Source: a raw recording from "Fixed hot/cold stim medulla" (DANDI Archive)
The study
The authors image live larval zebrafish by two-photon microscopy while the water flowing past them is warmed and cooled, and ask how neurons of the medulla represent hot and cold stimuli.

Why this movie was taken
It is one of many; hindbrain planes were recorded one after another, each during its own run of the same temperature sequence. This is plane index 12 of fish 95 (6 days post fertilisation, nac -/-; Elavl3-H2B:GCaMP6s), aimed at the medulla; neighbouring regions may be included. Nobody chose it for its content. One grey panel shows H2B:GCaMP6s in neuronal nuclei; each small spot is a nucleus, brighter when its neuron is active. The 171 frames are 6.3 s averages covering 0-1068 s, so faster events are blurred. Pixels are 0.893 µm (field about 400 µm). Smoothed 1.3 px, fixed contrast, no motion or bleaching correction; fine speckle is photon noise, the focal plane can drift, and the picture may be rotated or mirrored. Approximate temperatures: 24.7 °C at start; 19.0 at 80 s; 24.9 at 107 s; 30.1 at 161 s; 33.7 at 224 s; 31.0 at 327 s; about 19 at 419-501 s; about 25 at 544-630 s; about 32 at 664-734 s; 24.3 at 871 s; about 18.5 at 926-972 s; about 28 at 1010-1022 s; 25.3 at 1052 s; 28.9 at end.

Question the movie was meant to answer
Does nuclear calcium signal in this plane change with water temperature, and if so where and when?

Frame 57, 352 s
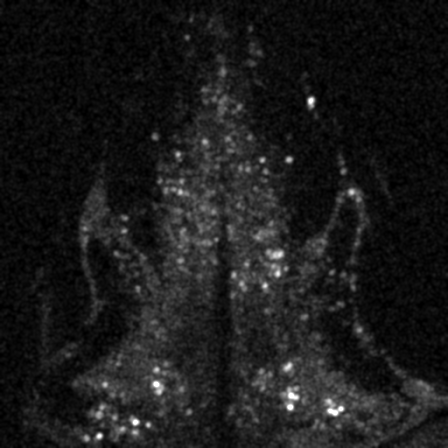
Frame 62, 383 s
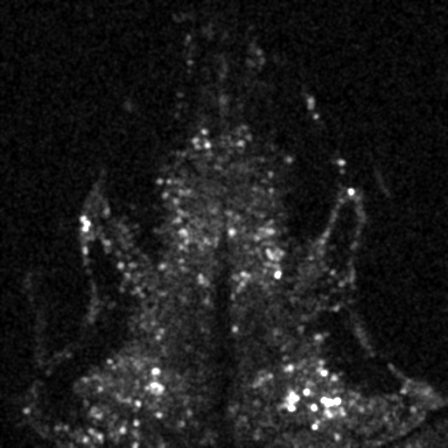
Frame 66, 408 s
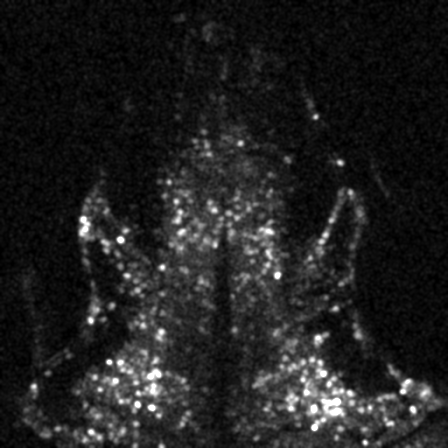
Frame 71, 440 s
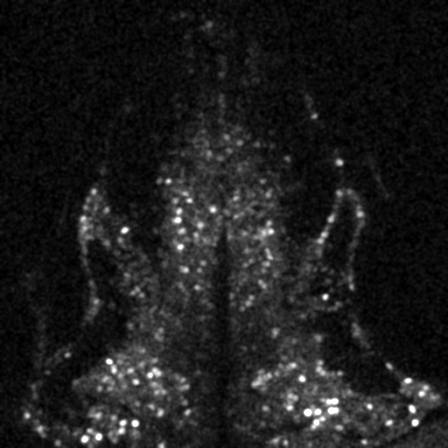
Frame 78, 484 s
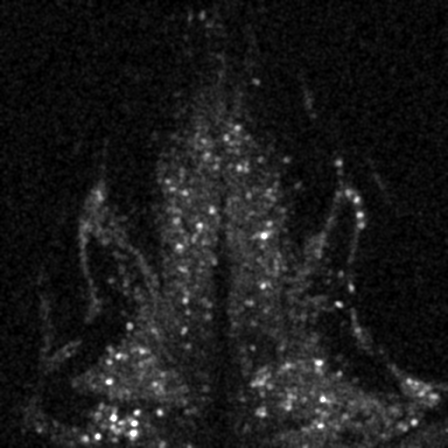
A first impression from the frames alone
Similar temperatures give very different activity depending on how fast the water is cooling: possible rate coding by cold-responsive neurons. In the fast second cooling the notes count about 67 bright nuclei at 383 s, near 24 °C. After the slow cooling from about 32 to 24.3 °C (734-871 s) they count only about 20 at 861-880 s. The lateral cluster bright at 383 s is largely dim at 823 s, although the outlines beside the brain suggest a similar plane. The same broad end lights up again from 886 s, when cooling speeds up. An absolute cool threshold would predict similar recruitment near 24 °C. Drive by rate of cooling, or adaptation during slow cooling, fits better. 823 s is warmer than 383 s, and 880 s is not the same plane, so neither comparison is perfect.

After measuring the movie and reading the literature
More active hindbrain neurons when cooling is fast
In all six recordings from three young zebrafish, more hindbrain cells were bright near 25 °C during one long fast cooling than during a later slow one, which suggests that recent temperature history matters, although movement of the imaging plane and the fixed order of the two coolings are not excluded.

When the water around a zebrafish larva cools, many hindbrain nuclei brighten. The first reader saw more of them near 24 °C in a fast cooling than in a slow one, and proposed coding of cooling rate.

What could not be tested comes first: no recording is free of focal drift, no z-stack is available, and the fast ramp always came first. The cause therefore stays open.

The difference itself is real on spot counts, in 6 of 6 movies from three fish. In the main movie at 24.5 °C, the lateral fields hold 17 and 29 bright nuclei in the fast ramp and 9 and 12 in the slow drift. Whole-field counts, divided by bulk brightness, are 87 and 50. Held-out ratios run from 1.77 in this movie to 1.15 in fish 71. The averaging and display were the same in both epochs and should not create this; the lack of motion correction could.

The plane moves with the stimulus, and by frames 136-141 the lateral cluster is partly out of plane. Frames 59-61 and 129-133 match better. In them, nuclei are fairly similar at 26.1 °C and then dim as slow cooling goes on, but in the fast ramp only the right side rises. Two of six movies have nearly equal planes in both epochs and keep the count effect, weakly in fish 71.

Several results speak against a simple story. Cells chosen by their first cold response do not show the difference consistently, and rise during the slow phase in 4 of 6 movies. At 26-28.5 °C the difference appears in 4 of 6.

A fixed cool threshold alone is unlikely: counts fall during slow cooling in 6 of 6 and on the cold plateau in 5 of 6. For counts, temperature relative to its running average over 80-160 s predicts better than absolute temperature, or temperature plus instantaneous rate, in 6 of 6. The cold population disagrees on time scale, preferring a 6-20 s cooling term in 5 of 6. Focal-plane components alone also predict it well. I give history-dependent responses about 50%, drift 25% and rate over seconds 15%.

Such coding is known elsewhere. Mouse cortical transient cool cells ignore slow onsets; mouse spinal cells accommodate to steady cold but ignore ramp speed; fly neurons track rate. What is left is a zebrafish hindbrain case at slow ramps, with cause and time scale undecided. No paper of this dataset was found. Registered traces and shuffled fast and slow ramps would decide.

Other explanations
A. Stimulus-locked focal drift, about 25% as main cause; it certainly contributes in main at f136-141. For: structural PC1 correlates with temperature at |r| 0.29-0.78; PCs predict activity. Against: fast-slow plane correlation is close to that of neighbouring frames in 2 of 6 movies (plane 0, 0.991-0.993 vs 0.995; fish 71, 0.992 vs 0.994), which keep the count effect, though it is weak in fish 71. These correlations are spot-suppressed and coarse, so a shift of a few µm could escape them. Nuclei fade over f129-133 while roughly plane-matched.

B. Cooling-rate drive over seconds, as the first reader proposed, about 15%. For: rate added to temperature helps counts in 2 of 6 (main, fish 71); a 6-20 s leaky cooling term helps the cold population in 6 of 6, by 0.01 in one. Against: instantaneous rate adds about nothing in 4 of 6 counts. Early in the third cooling, counts at 22-24 °C are below the second in 5 of 6, and early in the first cooling in 6 of 6; but those rates are also about 10-40% lower, so this is weak evidence.

C. Absolute cool threshold alone, under 5%. Against: count decline, plateau decay and hysteresis. Probe-to-fish lag would work the wrong way, and lagged temperature gave no gain.

D. Order, habituation or bleaching, about 5%. Bulk falls in 5 of 6 (main 27.8→21.5); normalising keeps the effect in 6 of 6, and fish 71's bulk is flat. A time trend helps plane 0 (0.49→0.61) and main slightly. The fast ramp always came first, so habituation is untested.

E. Spontaneous or movement-linked bursts: present; not measured separately.

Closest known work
Nearest: PMC9946826 (opened), mouse cortex. Same: transient cool neurons are not activated by slow onsets, and cooling is coded by size of change, "consistent with findings in primary sensory afferent neurons and spinal cord neurons". Differs: cortex, 2-10 s stimuli, about 1-130 °C/s.

PMC8374708 (opened), mouse lamina I. Same: cooling responses decline at stable cold. Differs: ramp speed (0.2-2 °C/s) did not affect response intensity, and end temperature mainly set it.

PMC10624821 (opened), fly projection neurons track rate, independent of direction and absolute temperature.

PMC13171105 (opening only), cold-selective lamina I cells in mouse.

What is left as new: the same kind of history dependence in larval zebrafish hindbrain at 0.02-0.16 °C/s. Rate-sensitive heat cells in larval zebrafish are recalled from memory and untested; the one id tried was not available.

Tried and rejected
A check gave no output; redone as a check. Cold cells chosen from all cold frames: fast greater than slow in 5 of 6, but clearly only in 2 (39.6/29.8, 42.5/30.5; others within about 8%). Cold cells from the first epoch: no consistent difference; plane mismatch or a threshold below 22 °C could explain it, untested. 26-28.5 °C: 4 of 6. Probe lag of 6-30 s: no gain. Structural PCs as drift covariate: not separable from activity. Could the processing have produced it? Averaging 6.3 s, smoothing, fixed contrast and the approximate gamma inversion were the same in both epochs, so they should not create the difference; the missing motion correction, single plane and use of six movies of a larger set could bias or create part of it.

